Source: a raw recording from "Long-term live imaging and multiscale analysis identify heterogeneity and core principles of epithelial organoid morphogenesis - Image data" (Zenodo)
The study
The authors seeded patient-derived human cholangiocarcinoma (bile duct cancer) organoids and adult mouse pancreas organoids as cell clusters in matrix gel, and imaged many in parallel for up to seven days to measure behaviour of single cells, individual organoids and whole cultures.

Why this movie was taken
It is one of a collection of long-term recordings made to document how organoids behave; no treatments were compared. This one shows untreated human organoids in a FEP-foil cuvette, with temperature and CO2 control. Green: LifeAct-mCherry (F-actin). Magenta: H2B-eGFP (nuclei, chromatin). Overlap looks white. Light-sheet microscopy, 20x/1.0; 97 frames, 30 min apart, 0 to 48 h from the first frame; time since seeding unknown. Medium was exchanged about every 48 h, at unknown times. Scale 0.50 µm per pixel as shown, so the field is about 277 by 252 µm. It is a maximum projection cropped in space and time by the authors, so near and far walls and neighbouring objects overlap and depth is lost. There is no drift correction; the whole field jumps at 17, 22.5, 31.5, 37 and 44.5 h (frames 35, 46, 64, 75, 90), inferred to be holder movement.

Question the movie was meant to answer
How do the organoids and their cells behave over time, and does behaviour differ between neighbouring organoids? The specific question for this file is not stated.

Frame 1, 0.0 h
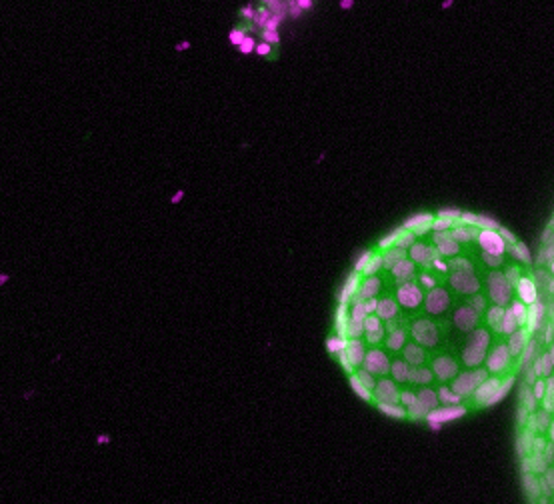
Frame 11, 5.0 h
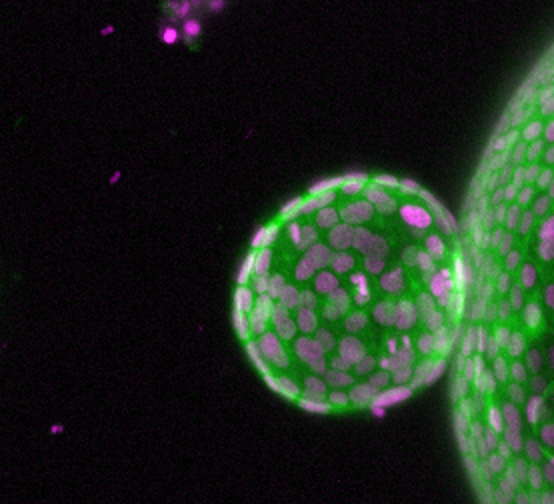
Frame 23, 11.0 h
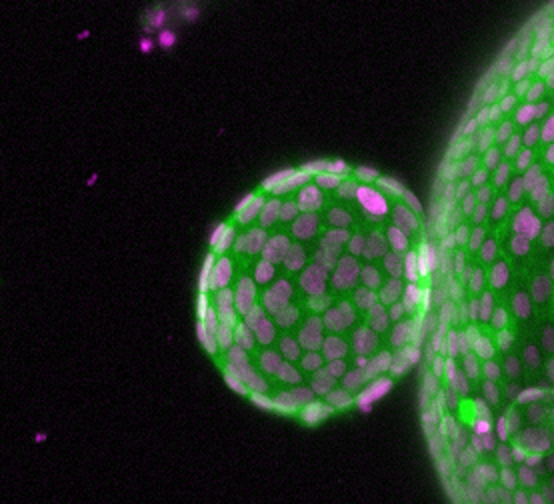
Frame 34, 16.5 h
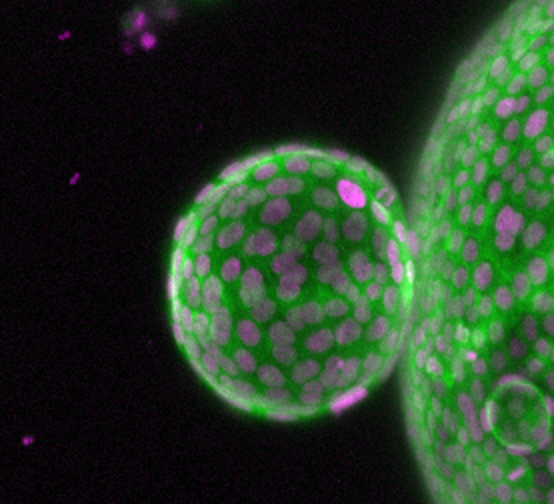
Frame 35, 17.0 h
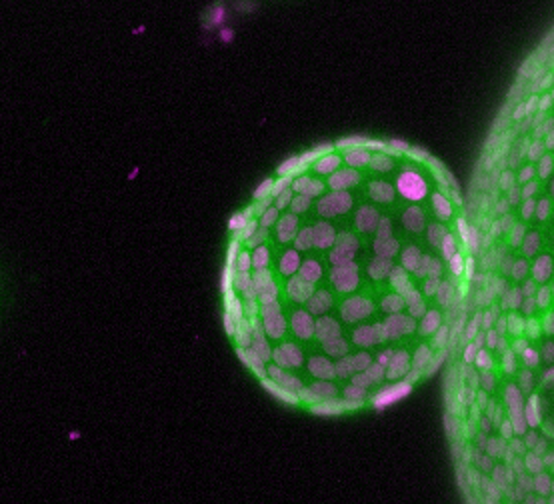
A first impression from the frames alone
The brightest nucleus persists for 48 h without a visible mitosis while its outline enlarges. Seen: one H2B-bright nucleus is recognisable in every sheet, never forms a plate or a sister pair, and goes from about 16 by 9 to 19 by 13 µm. Other wall cells divide repeatedly, and the cyst surface grows nearly threefold at roughly constant nuclear density. Known: a stable histone reporter is diluted by division and can accumulate in cells that do not divide. Inference: an endoreplicating, senescent-like or arrested polyploid tumour cell inside a cycling epithelium. The outline could also grow because the nucleus flattens or turns toward the viewer.

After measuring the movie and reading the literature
One large bright nucleus, no division seen, 48 h
In a growing bile-duct-cancer organoid, one cell with an unusually large, bright nucleus was followed for two days without a visible division while neighbours divided; its outline nearly doubled in area, but much of that can come from the nucleus turning towards the camera, and why it did not divide is untested.

What is untested comes first: these projections hold no measure of DNA content, cell-cycle state, senescence or 3D volume, so the first reader's arrested, senescent or endoreplicating cell cannot be judged. The one comparison available went against reading arrest from appearance: in hCCAO_04 a nucleus of the same projected size condensed and divided. Of five bright nuclei followed, three showed no division in their windows and two divided.

What is seen is solid for one cell. A hollow cholangiocarcinoma organoid grows from 52 to 93 um radius while its wall cells divide. Its brightest nucleus was measured in 97 of 97 frames; area never changes by more than about 8% between frames and no plate or pair appears. Division is visible with the same measure elsewhere. Only an aborted mitosis shorter than 30 min could hide.

The outline enlarges from 106 to 198 um2, and the projection produces part of this. As the cyst inflates, the nucleus moves from its rim toward its face (0.96 to about 0.67 of the radius), so a flat nucleus turns into view. Growth is mainly along the foreshortened direction (8.9 to 14.0 um, against 16.4 to 18.3 um), and area follows position (r = -0.71). Correcting for tilt leaves 15-61% depending on assumed thickness. At nearly matched position area still rises 17%, but mean signal falls 14%, as flattening at constant volume would give. Turning alone is probably not enough; turning with flattening may be.

The nucleus is large: late on about three times the median of position-matched neighbours and above all 34 matched measurements. Mid-movie, however, some accepted objects are as large or larger, possibly merged nuclei. LifeAct shows a brighter territory of roughly 50 by 30 um around it from frame 58, which suggests a large cell. But other nuclei overlap it, and over the whole movie the ring around the nucleus is no brighter than elsewhere.

Brightness relative to neighbours rises from 1.8 to 3.4, because neighbours dim. Dilution by division is one reading. Unequal expression of the unsorted lentiviral reporter, early clipping and thinning of neighbours are others. Summed signal is flat in the second half, and a maximum projection cannot give total H2B.

The passages read in the source paper do not describe this cell; they say only that organoids with large nuclei divide less. The nearest opened work, PMC9957731, already shows polyploid giant cells live in H2B-labelled ovarian cancer organoids. What remains is one descriptive case, worth checking in the authors' 3D stacks.

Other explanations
1. Turning toward the viewer, with flattening, at constant volume explains the outline change: about 0.5. For: position 0.96 to about 0.67 R, mainly radial growth, r = -0.71 with position, falling mean signal. Against: turning alone needs almost no thickness and still leaves about 15%; matched neighbours enlarge only slightly with position (early medians 62-66 to 72 um2).
2. Higher transgene expression makes it bright: contributes with about 0.6. The reporter is an unsorted lentiviral EF1A H2B-eGFP:T2A:LifeAct-mCherry construct, so expression can vary. Late LifeAct excess fits; early LifeAct (0.85) and the whole-movie median (90 against 89) do not. Does not explain size or lack of division.
3. Ordinary long cycle or G2, mitosis before or after the window: about 0.35. A same-size nucleus in hCCAO_04 divides. Cyst area rises about 3.2-fold, so some lineages without division in 48 h are expected; their share was not counted.
4. Post-hoc choice of the most conspicuous nucleus: true by design; nucleus B also persists, so A is not unique.
5. Identity swap or missed full mitosis: very unlikely given 97 of 97 frames continuous. Endomitosis without separation shorter than 30 min is not excluded.
6. Dying cell: unlikely; it keeps a smooth textured interphase outline and does not condense.

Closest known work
Nearest opened: PMC9957731 (passages): time-lapse of H2B-mCherry patient-derived ovarian cancer organoids with polyploid giant cells arising by endoreplication, endomitosis and nuclear fusion among normally dividing cells. Same: large nuclei followed live in tumour organoids. Differs: other tumour, direct cell-cycle evidence, far more elaborate giant nuclei. Left as new: only one descriptive case in a cholangiocarcinoma cyst wall, without ploidy evidence.
PMC7903752 (passages): same dataset; large nuclei with fewer divisions, per organoid. PMC10726876 (passages): enlarged nuclei and cells as senescence mark and result of genome duplication, mainly 2D, drug-treated; warns that 3D tissue needs volume. PMC5177773, PMC11269155, PMC4448210, PMC8395494 (abstracts only): giant-cell cycle after paclitaxel; review; H2B-GFP retention in arrested myeloma cells; cholangiocarcinoma organoid protocol.

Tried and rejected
First trackers lost the nucleus after jumps at frames 35 and 75; those stretches were discarded. Summed H2B over the outline (15 to 31, flat after frame 49) is not total H2B, because a maximum projection keeps only the brightest plane, so it is not used as evidence for synthesis. Deprojection at frame 1 (387 um2 at 0.96 R) is unreliable. LifeAct ring test: no excess early or over the whole movie. Nucleus B: printed area 100-140 um2 without a trend, but adjoining debris spoils outlines (solidity down to 0.78), so it is qualitative. That bright, large nuclei are generally arrested: rejected by hCCAO_04. Not done, and no calls remain: counting the share of all cells that do not divide, checking whether the largest accepted neighbours are merged nuclei, frame-by-frame tracking of the hCCAO_02 nucleus.

